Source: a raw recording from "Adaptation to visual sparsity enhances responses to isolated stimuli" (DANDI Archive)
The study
The authors image genetically targeted neurons of the motion-vision pathways in the optic lobe of living, head-fixed Drosophila by two-photon microscopy while the fly views light and dark patterns. They ask whether and how responses depend on stimulus sparsity, that is, whether contrast changes are rare and isolated or dense. The collection covers several cell types of the ON (brightening) and OFF (darkening) pathways.

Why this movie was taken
It samples Tm2, an OFF-pathway medulla cell type, expressing GCaMP6f (brighter = more calcium), in a female 2-7 days old (listed genotype w_+;R28D05AD_UASGC6f;R82F12DBD_+). One optical plane. Top: fluorescence, background-subtracted. Bottom: change from each pixel's median in this clip (grey none, white brighter, black dimmer). The clip is one minute (0-59.69 s, 195 frames) starting 5.7 min into a 15 min recording; 4 raw frames are averaged per frame, about 0.31 s each at the stated 13 frames/s (the file also carries a conflicting rate of 3). Both panels are smoothed. Stimulus identity and times, scale and orientation are not recorded, and no structures are labelled. Speckle is photon noise; paired black and white edges may be tissue motion; faint stripes may be stray stimulus light. Nobody chose the clip for its content; it may be uneventful.

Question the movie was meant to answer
Does Tm2 calcium change during visual stimulation, and if so where, when and in which direction?

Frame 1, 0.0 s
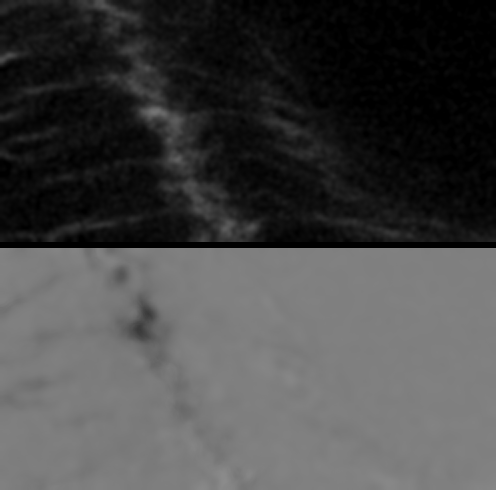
These are Tm2 neurons, columnar cells of the fly's OFF pathway. In other work, each Tm2 collects input in the medulla, largely from the lamina neuron L2, with L4 also contributing. It sends an axon through the second optic chiasm to the lobula, where it synapses onto T5, the OFF direction-selective cell. Darkening in a column's small patch of the visual field depolarizes Tm2 and opens calcium channels, while bright bars on a dark background lower its calcium [PMC8371135]. Because the columns form a retinotopic map, neighbouring stretches of an arbor layer report neighbouring points in space. GCaMP6f will show whether light and dark patterns raise or lower calcium here, and how locally.

Tm2 arbors from many columns merge into the bright oblique band, while the thin, roughly parallel processes crossing toward it look like individual neurites. Thin processes continue on the band's other side, bend and converge into fainter strands. Tm axons gather into bundles between medulla and lobula [PMC6797552], so these strands are probably axons leaving the medulla rather than a second arbor layer; without labels this stays a guess.

Calcium is uneven at the outset: one cluster of arbors in the upper part of the band sits clearly below its clip median, and the neurites beside it are low too, while the lowest arbors are near theirs. Those columns may be suppressed by local brightening, or may simply be at baseline before stronger later activity. One frame cannot separate these.

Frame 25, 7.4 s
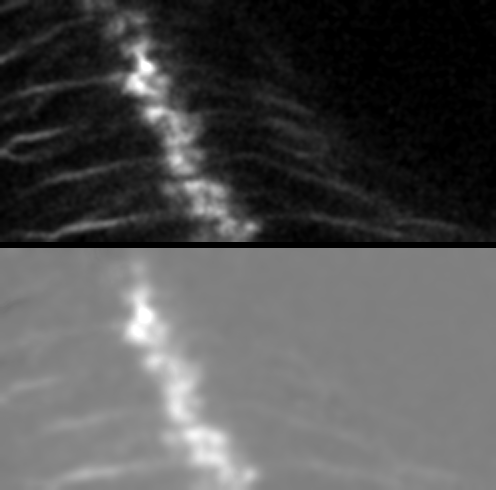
The Tm2 columns fire five bursts of calcium entry, and each passes along the map in the same order. At 0.6 s calcium is high only in the lowest arbors while the upper cluster is low; by 0.9 s the whole band is high, and by 1.5 s only the neurites and topmost arbors remain slightly raised. The sequence repeats, lower arbors first and upper ones about 0.3-0.6 s later, around 3.1-3.7, 4.6-5.5 and 5.8-6.2 s, with troughs below the median between most bursts as calcium entry stops and pumps and buffers clear the load. A fifth rise begins in the lowest arbors at 7.1 s, and now nearly the whole band is at two to three times its median, while the topmost arbors rise less and the upper neurites are still near median.

The tissue jitters slightly sideways, but opposite changes at the two ends of one layer cannot come from a shift. Probably a dark pattern moves across the columns' visual field and depolarizes them in turn, though stimulus times are unknown. The axon strands rise too, by roughly a quarter, against about a doubling in the arbors.

The cluster that began low now doubles its calcium signal, which favours the earlier reading of low calcium before larger activity, without excluding suppression by brightening.

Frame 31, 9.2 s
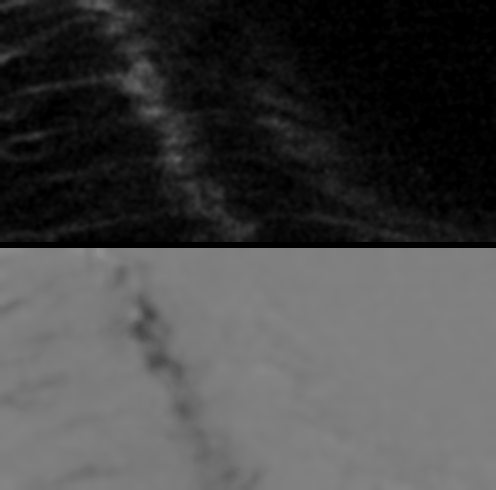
The Tm2 columns pass one more wave along the map, then stop taking in calcium and clear their load within about a second. At 7.7 s the topmost arbors, the upper cluster and the upper neurites peak while the lower arbors have already weakened. At 8.0 s the lower arbors are high again while the middle arbors have dropped, and at 8.3 s the emphasis is back in the upper cluster with the whole band raised. Calcium then falls to near median by 8.9 s and, at 9.2 s, to about 40% below it along the band, with the neurites low as well.

The repeated lower-to-upper order fits dark contrast reaching neighbouring columns in turn. Since Tm2 signals with graded voltage, the final trough may reflect lost OFF drive or hyperpolarization by brightening, which would close calcium channels open at rest.

The axon strands brightened modestly with the upper arbors at 7.7 s, and at 9.2 s they have dipped by only about an eighth. The fall is therefore much deeper in the arbors, which a uniform dimming would not produce.

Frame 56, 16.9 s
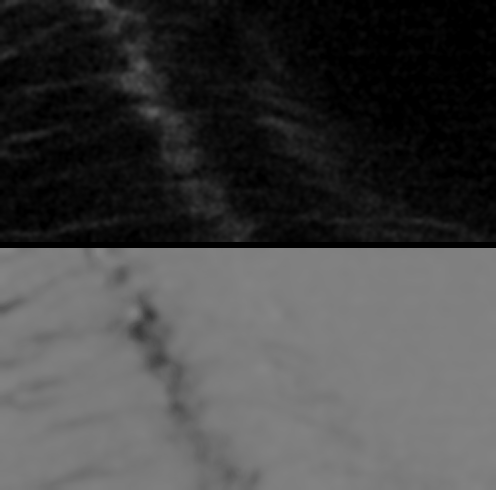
The Tm2 columns come out of a quiet spell with three waves of calcium entry, each starting in the lower arbors, with a second quiet spell between. Calcium stays low until 10.8 s. At 11.1 s it rises in the lower arbors while the topmost are below median, and at 11.4 s the topmost peak. At 11.7 s only the lowest arbors are slightly raised; the whole band is high at 12.0-12.3 s, and by 12.9 s only the upper cluster is, with the lowest arbors below median.

From 13.2 to 14.8 s calcium falls to about half its median along the band. The clearest wave follows: at 15.1 s the lower half of the band more than doubles while the topmost arbors and upper neurites are still low, and at 15.4 s those peak as the lower end fades. The burst is over by 15.7 s, and after a small rise at 16.0 s the band and neurites are low again now. Opposite changes in one layer, repeated in one order, favour dark contrast crossing the columns' visual field, although separate flashes in sequence would look similar.

Because the troughs before and after this wave reach nearly the same floor, they may be a resting level between inputs, which weakens my earlier emphasis on hyperpolarization by brightening without excluding it.

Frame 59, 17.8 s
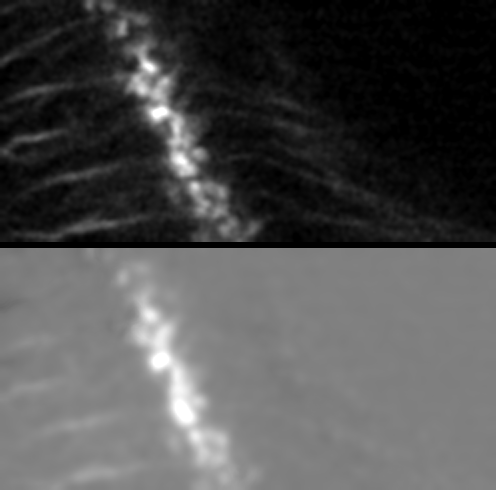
The Tm2 columns leave their low-calcium state in a rapid, ordered burst of calcium entry. Calcium stays low along the band at 17.2 s, then at 17.5 s rises only in the lowest arbors while the upper cluster and neurites are still at less than half their median. By 17.8 s nearly the whole band is high, most strongly the middle and lower-middle arbors at about two and a half times median. The lower neurites have risen with the arbors beside them, while the upper ones have only climbed back to their median, so each neurite seems to follow the columns it joins.

This repeats the lower-to-upper order of 15.1-15.4 s, as if a dark edge crossed these columns' patches of visual field; two separate darkenings would look similar.

The axon strands climb from about a quarter below their median back to it, so they take part weakly. They also shift sideways between these moments, which may blur fine detail, but the lower arbors' rise before that shift supports real calcium entry.

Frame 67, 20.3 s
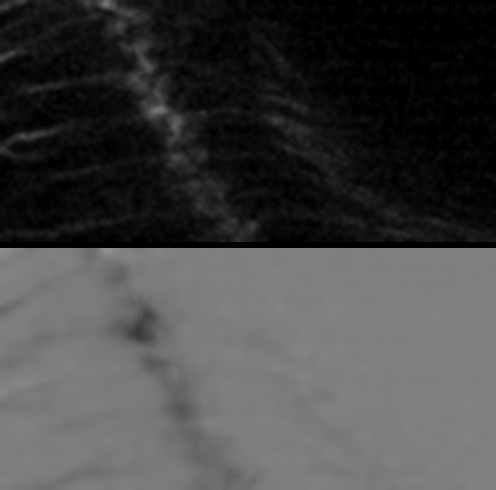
The Tm2 columns go through two cycles of calcium entry and clearance, with the lower arbors leading the upper ones each time. By 18.2 s the lower end has already dropped to or below its median while the upper cluster and top neurites stay high. At 18.8 s this reverses: the lower end has risen again while the upper cluster is low. A weaker burst spans the band at 19.1 s, strongest in the middle arbors, the lower end fades first at 19.4 s, and nearly the whole band is low by 20.3 s.

Every clear burst so far has started at the lower end, which makes a pattern moving one way across the columns' visual field more likely than unrelated darkenings, though stimulus records would be needed to prove it. The second burst may be weaker because of adaptation or lower contrast.

Mixed bright-dark edges at 18.8 and 20.0 s show some sideways movement. At 20.3 s the axon strands are still sharp and have dropped by only a fifth, while the main band has lost over two fifths, so displacement is an unlikely cause of such troughs.

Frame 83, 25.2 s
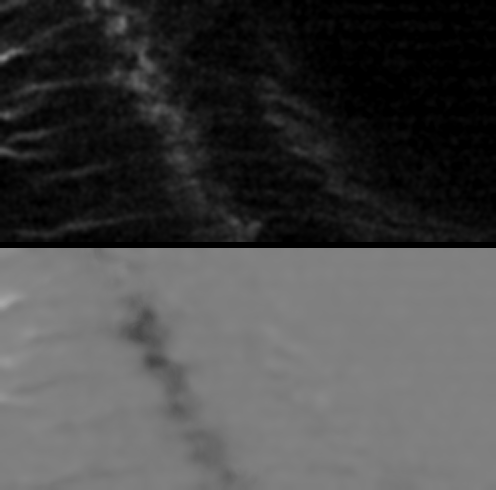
The Tm2 columns stay in a prolonged low-calcium state instead of starting another burst. From 20.6 to 23.4 s the main band sits at about half its median, the neurites lower still, and the axon strands about a third below theirs. Every compartment is therefore quiet together, so the columns probably lack strong OFF drive, whether under steady light, brightening or a pause between stimuli. The tissue keeps jittering sideways as much as before, yet the band's calcium barely varies, which shows that this movement does not make the large bursts.

At 23.7 s calcium steps up slightly in all compartments, most in the neurites, which return close to median while the band stays a quarter or more below. This could be a weak tonic depolarization or a small change of focus. At 24.6 s the middle and lower arbors briefly come near median.

Now the neurites are high only at their ends farthest from the band, while the band itself is still about 40% low. Calcium may be rising first in these parts of the cells, or in neighbouring columns whose arbors lie outside the plane.

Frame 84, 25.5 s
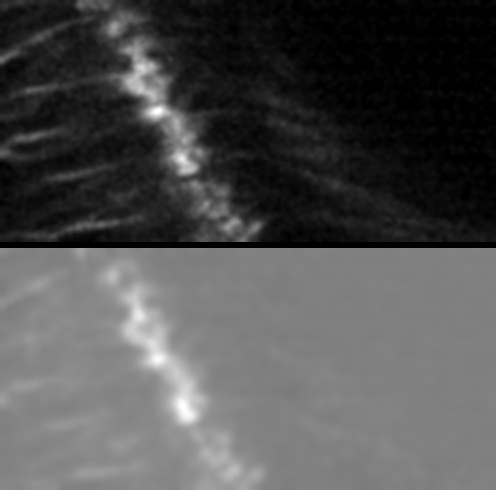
The Tm2 columns end their long quiet period with an abrupt, nearly synchronous burst of calcium entry. Within about 0.3 s the main band goes from about 40% below its median to nearly double it, all along the imaged map. Unlike the earlier bursts, this one shows no lower-arbor lead. Probably a darkening reached all these columns almost together and opened their calcium channels, but an edge crossing faster than the frame interval would look similar.

The far ends of the neurites, which had risen at 25.2 s, are still raised, and their shafts have joined them. Calcium in the neurites therefore began to climb before the arbors did, whereas in the earlier bursts the upper neurites rose with or after them. If those ends belong to columns beyond the upper cluster, activity may now be arriving from that side.

The tissue shifted sideways, and thin axons crossing the gap came into view, which may alter fine detail. The axon strands are only slightly above median while the band is far above it, favouring a real calcium rise in the arbors.

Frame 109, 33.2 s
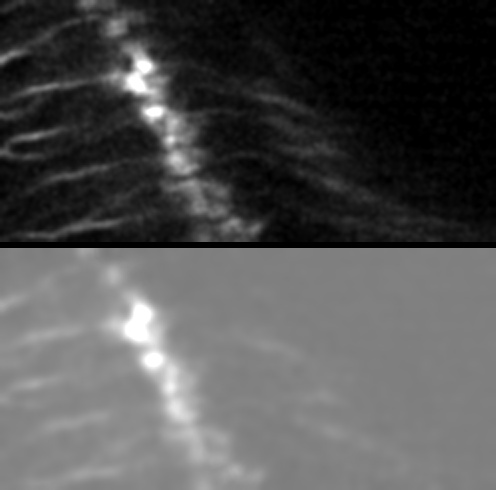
The Tm2 columns fire repeated brief bursts, and the order along the map has reversed: the upper columns now lead. The synchronous burst is mostly gone within 0.3 s and the whole band is below median at 26.8 s. At 27.1 s the topmost arbors and the far ends of the neurites rise while the lower arbors are still low, and at 27.4 s the whole band doubles. The same lead appears at 29.5 s, before bursts at 29.8 and, more strongly, 30.5 s; at 30.8 s calcium lingers only in the middle and lower arbors. At 31.7 s the upper columns peak and at 32.0 s the lowest do. The neurite ends rise again at 32.9 s, and now the band is high throughout, most in the upper cluster, where the burst is stronger than at 25.5 s.

Earlier the lower arbors rose first and faded first. A dark pattern moving the opposite way across the columns' visual field would explain the change, though independent local darkenings are not excluded.

The neurites' early rise recurs with the arbors still low, so it is more likely real calcium entry than focus. The axon strands now rise by about a third, so the signal probably reaches the output axons too.

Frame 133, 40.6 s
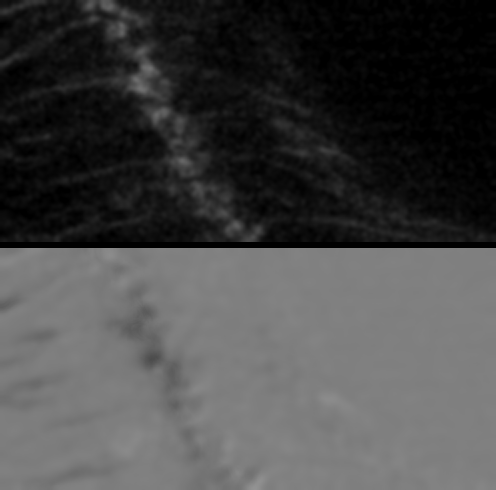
The Tm2 columns reach their highest calcium so far in two plateaus, separated by short bursts and dips, then clear it within about 0.6 s. After the bursts at 33.2-33.8 s the band falls to near median at 34.2-34.5 s. From 34.8 to 36.0 s most of it stays at about twice its median or more, dropping below only by 36.6 s. Brief rises follow at 36.9 and 38.2 s, with dips below median at 37.5 and 38.5 s. A second plateau runs from 39.1 to 40.0 s and is strongest, with the neurites, at 39.4 s. Closely spaced darkenings whose calcium sums, or a longer dark period, would explain these plateaus.

The upper side still leads: the neurite ends and topmost arbors rise first at 34.5, 37.8 and 38.8 s, and the middle and lower arbors hold calcium last at 37.2 and 40.3 s.

The neurites swing as widely as the arbors, which makes calcium entry in them likely. The axon strands rise by about 60% at both plateaus and fall more slowly: at 36.6 s they are still raised with the band below median. Now the band and neurites are low and the strands at median, so OFF drive has probably lapsed.

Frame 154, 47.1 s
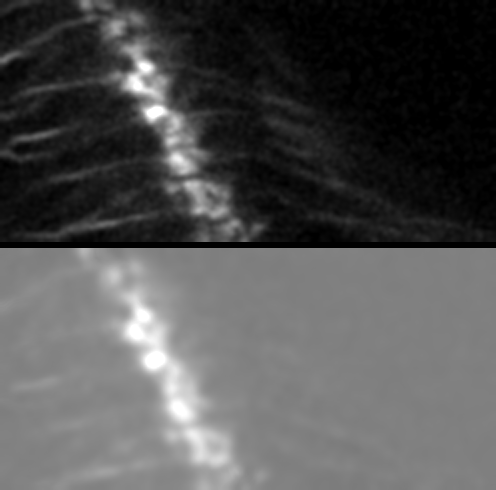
The Tm2 columns alternate between map-wide calcium entry and clearance, and activity keeps arriving from the upper side. Bursts at 41.2, 41.8 and 42.8 s leave the band below median by 43.7 s. At 44.0 s only the topmost arbors and the far parts of the neurites rise; at 44.3 s the middle and lower arbors roughly double, and at 44.6 s calcium remains only at the lowest end while the upper cluster is low. At 44.9 s it is back in the topmost arbors and neurites alone, stopping abruptly partway down the upper cluster. Such a boundary within one layer fits darkening confined to some columns' visual field, or an edge caught mid-crossing.

After a trough at about half the median from 45.8 to 46.5 s, the same lead appears: the topmost arbors and neurite ends rise at 46.8 s while the lower arbors are still 40% low, and now a strong burst fills the band at more than twice its median.

The upper neurites have already passed their peak as the band reaches its own, so they lead these arbors rather than follow them. The axon strands are only about a tenth above median, so calcium entry is probably concentrated in the arbors and neurites.

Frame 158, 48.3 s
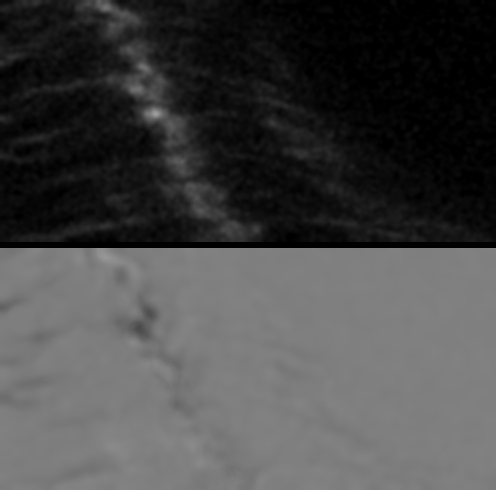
The Tm2 columns clear most of the burst at once, take up calcium a second time, then lose it from the upper cluster first. The band is back near median by 47.4 s, and at 47.7 s calcium is high again in the topmost and middle arbors, with a weaker rise toward the lower end. At 48.0 s the middle and lower arbors remain high while the topmost have fallen back; now most of the band is near median, and the upper cluster and several neurites are below it.

This reverses the order at 18.2-19.4 s, when the lower end faded first, so OFF drive probably does not always cross the map in the same direction.

The first drop, measured from the floor of the recent troughs, removes about two thirds of the signal in 0.3 s, as quick clearance after a brief calcium entry could. The neurites were already moderately high at 47.1 s and roughly double their median at 47.7 s together with the topmost arbors, falling again with them at 48.0 s. They therefore behave like the columns they join, and no separate delay is needed.

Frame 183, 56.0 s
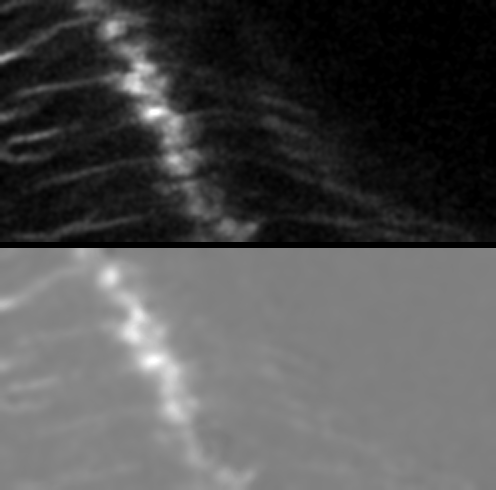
The Tm2 columns fire two more bursts, fall into a deep quiet spell, and restart from the lower side of the map. At 49.2 s the whole band doubles; at 49.5 s calcium remains mainly in the middle and lower arbors while parts of the upper cluster are low. At 50.2 s the far ends of the neurites rise with the band still low, and at 50.5 s a second burst follows, strongest in the middle arbors, where its last trace lies at 50.8 s. So the upper side still leads. Only a small rise in the upper cluster, partly sideways movement, interrupts the decline at 52.3 s.

From 52.9 to 54.5 s calcium sits at about half its median or less in arbors and neurites and a third or more below in the axon strands, as in the pause at 20.6-23.4 s. Probably OFF drive has lapsed again.

At 54.8 s the middle and lower arbors rise while the topmost arbors and upper neurites are still low; by 55.1 s all have joined. Lower arbors are again favoured at 55.7 s, and now the topmost, upper and middle arbors are high and the lower end only modestly raised. The lower-first order of the opening 20 s has thus returned, as if the pattern reversed direction across the pause.

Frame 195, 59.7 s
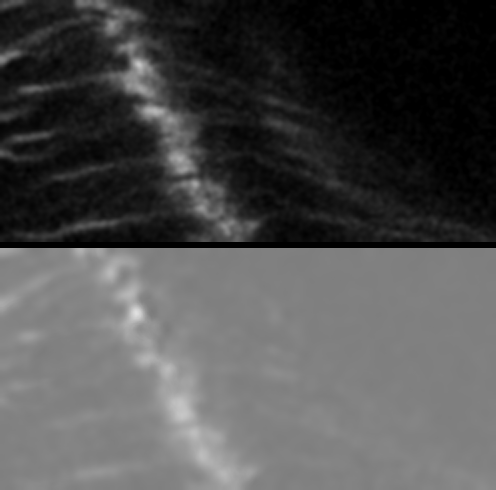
The Tm2 columns clear one burst within about 0.6 s, then alternate between the two ends of the map for the rest of the clip. At 56.6 s most of the band is below median and only the lowest arbors are slightly raised; paired edges in all structures show sideways movement, but the band's overall dimming suggests a real fall too. At 56.9 s the middle and lower arbors are nearly doubled while the topmost stay near median, and at 57.2 s the topmost peak as the lower end fades. This exchange repeats about every 0.6 s: middle and lower arbors dominate at 57.5, 58.2, 58.8 and 59.4 s, topmost and upper ones at 57.8, 58.5 and 59.1 s. Now calcium is moderately high throughout.

The upper neurites rise and fall with the topmost arbors, near median when the lower arbors dominate, which supports column-specific calcium entry in them. Opposite phases at the two ends fit a repeating pattern of dark stripes passing over the columns, and the restart at 56.6-56.9 s again begins at the lower end. Because each cycle spans only two frames, the direction during the alternation and its true rate cannot be read. The sideways jitter alternates at a similar rate, but in the quiet spells it left the calcium signal almost unchanged.

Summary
Tm2 cells are columnar OFF neurons. In other work, local darkening, relayed mainly by L2, depolarizes them, opens calcium channels and drives output to T5 in the lobula. Here the main arbor layer repeatedly took up calcium and cleared it, often within about 0.6 s, in three active periods separated by pauses (20.3-25.2 and 52.9-54.5 s) in which every compartment fell quiet. In the first 20 s each clear burst began in the lower arbors and reached the topmost about 0.3 s later, most plainly at 15.1-15.4 and 17.5-17.8 s. After a nearly synchronous burst at 25.5 s the order reversed: topmost arbors and neurite ends led at 27.1, 44.0 and 46.8 s, and the lower arbors faded last. Calcium was highest in plateaus at 34.8-36.0 and 39.1-40.0 s. After the second pause the lower arbors led again at 54.8 s, and the clip ended with the two ends alternating about every 0.6 s. Neurites followed the columns they join. The fainter strands, probably axons leaving for the lobula, followed more weakly. Dark patterns moving first one way and then the other across the columns' visual field probably explain this. Sideways jitter was equally large in the first pause, when calcium hardly changed, so it did not make the bursts.

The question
Partly. Tm2 calcium clearly changes, in the main arbor layer and neurites by up to two to three times the median and in the axon strands by roughly a third to a half as much. It lies well above the median at 25.5, 39.4 and 47.1 s and moderately above at 59.7 s, and near half of it at 16.9, 22.8 and 53.5 s. Local timing shows best at 15.1, 17.5, 44.9 and 54.8 s. The movie cannot show that stimuli caused these changes, that darkening raised calcium, or that sparsity mattered, because stimulus times and identity are missing. Low values do not prove suppression either: separate troughs reach similar floors, so they may simply be returns to rest, with the clip median lying above resting calcium.

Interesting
First, the order of activity along the map switches between active periods: lower-first up to 20 s, upper-first from about 27 to 51 s, lower-first again from 54.8 s. A pattern that changes direction would do this; independent local darkenings would have to keep one order within each period. I am confident of the first reversal, moderately so of the second, because the last cycles are only two frames long, and unsure of the stimulus. Faster imaging with receptive-field mapping and edges moved in known directions would test it.

Second, the far ends of the neurites lag the lower arbors in the first period and lead them in the second, so they carry visual timing of their own, probably from columns on the upper side of the map. I am moderately confident; volume imaging that traces each neurite to its arbor would test it.

Third, the axon strands change less than the arbors and clear more slowly, being still raised at 36.6 s with the band below median. Calcium channels may be sparse there, with some calcium or indicator spreading from the arbors, or out-of-plane axons may dilute the signal. I am moderately sure of the mismatch, not its cause. A co-expressed calcium-insensitive fluorophore and imaging of the lobula terminals would separate these.

